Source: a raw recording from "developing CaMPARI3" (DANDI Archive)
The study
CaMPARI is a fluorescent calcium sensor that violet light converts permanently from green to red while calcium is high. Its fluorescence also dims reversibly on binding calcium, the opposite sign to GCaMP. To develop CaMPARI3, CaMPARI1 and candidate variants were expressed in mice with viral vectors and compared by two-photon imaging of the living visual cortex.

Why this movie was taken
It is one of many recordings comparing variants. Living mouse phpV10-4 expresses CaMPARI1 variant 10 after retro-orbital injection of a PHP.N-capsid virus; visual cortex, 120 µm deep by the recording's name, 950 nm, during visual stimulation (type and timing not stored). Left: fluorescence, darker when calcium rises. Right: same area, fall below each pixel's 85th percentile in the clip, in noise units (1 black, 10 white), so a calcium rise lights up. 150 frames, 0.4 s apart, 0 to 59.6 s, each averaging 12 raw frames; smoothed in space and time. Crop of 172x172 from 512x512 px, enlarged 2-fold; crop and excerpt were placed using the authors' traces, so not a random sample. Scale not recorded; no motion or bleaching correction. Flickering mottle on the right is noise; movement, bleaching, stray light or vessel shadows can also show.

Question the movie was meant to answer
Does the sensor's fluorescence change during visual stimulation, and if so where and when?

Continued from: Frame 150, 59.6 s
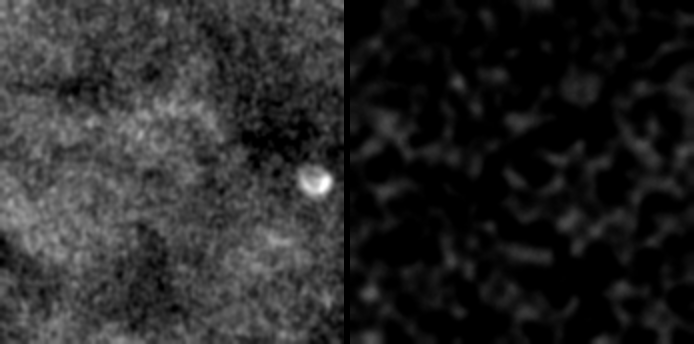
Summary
In superficial visual cortex, spiking or synaptic drive admits calcium into neurons. CaMPARI binds it and dims, then recovers as pumps and buffers clear it. Over this minute the whole field dimmed by about 1 to 2% again and again. Falls began near 7, 15, 23, 31, 39, 47 and 55 s, with one already under way in the first 2.5 s; each usually lasted up to about four seconds and then recovered. The cycle is 8 s long. Every part of the field, including the darker patches, dimmed at nearly the same time, while the small patches within each fall differed from one fall to the next.

One sensor-rich cell, probably a neuron, stayed much brighter than its surroundings. It dimmed as a whole by 3 to 4% at 46.8 to 50 s and near 59.2 s, and by nearly 3% at 27 and 37 s, only about 2 to 3% beyond the neuropil. Its nuclear notch, a nearby neurite and a small fragment sharpened and faded at different times, which fits slight movement through the focal plane.

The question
Yes, fluorescence changes, and its timing looks stimulus-driven, but it cannot be assigned to calcium. Another recording from the same mouse, 20 µm deeper, falls with the same 8 s cycle at the same phase, counted from the start of each recording, to within about 0.3 s. Spontaneous vessel oscillation or chance would not line up like that; an external schedule would. Four clips from other mice show no clear match. The deepest fall here is at 48.8 s; 38.0 and 52.4 s lie in quiet phases. Because the change is field-wide, neuropil calcium, blood absorption and stray light from a screen all remain possible. Gratings lower the fluorescence even of calcium-insensitive GFP in layer 2/3 of visual cortex, probably through blood absorption (PMC12119086). No local response is resolved: the strongest compact candidates, above the neurite's arch at 24 s and beneath it at 40.4 s, reach about 4 to 6% but are hardly larger than random upward fluctuations. This does not show that variant 10 fails: the cell may not have been driven, or its response may have been too small.

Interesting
1. The falls follow an 8 s cycle with about four seconds of dimming. I am confident in the rhythm, fairly confident that it follows the stimulus, and unsure of the cause. The authors' related CaMPARI2 work showed gratings for 4 s, though with 8 s blanks (PMC6202339). The recording's length would hold forty 8 s cycles. The stimulus log, blank trials and a calcium-insensitive fluorophore would settle it.

2. The falls are broader in the second half. Part of this is a slow decline of about 1.4% over the minute, from bleaching or drift, because late frames are compared with a high level from the whole clip. But the last three falls are also deeper against their own flanks, so a stronger tissue response or larger blood change is possible. I am fairly confident in the trend, but not in its origin.

3. The sensor-rich cell's deepest dips fall within the dim phases near 48 and 58 s, yet others, at 27 and 37 s, come as the tissue recovers or is already back. A weak response, movement or noise could each explain this, and part of its brightest lobe is clipped in the display. Excess sensor could also buffer its calcium. I have low confidence in any of these. Unsmoothed traces averaged over stimulus repeats would distinguish a response from the rest.

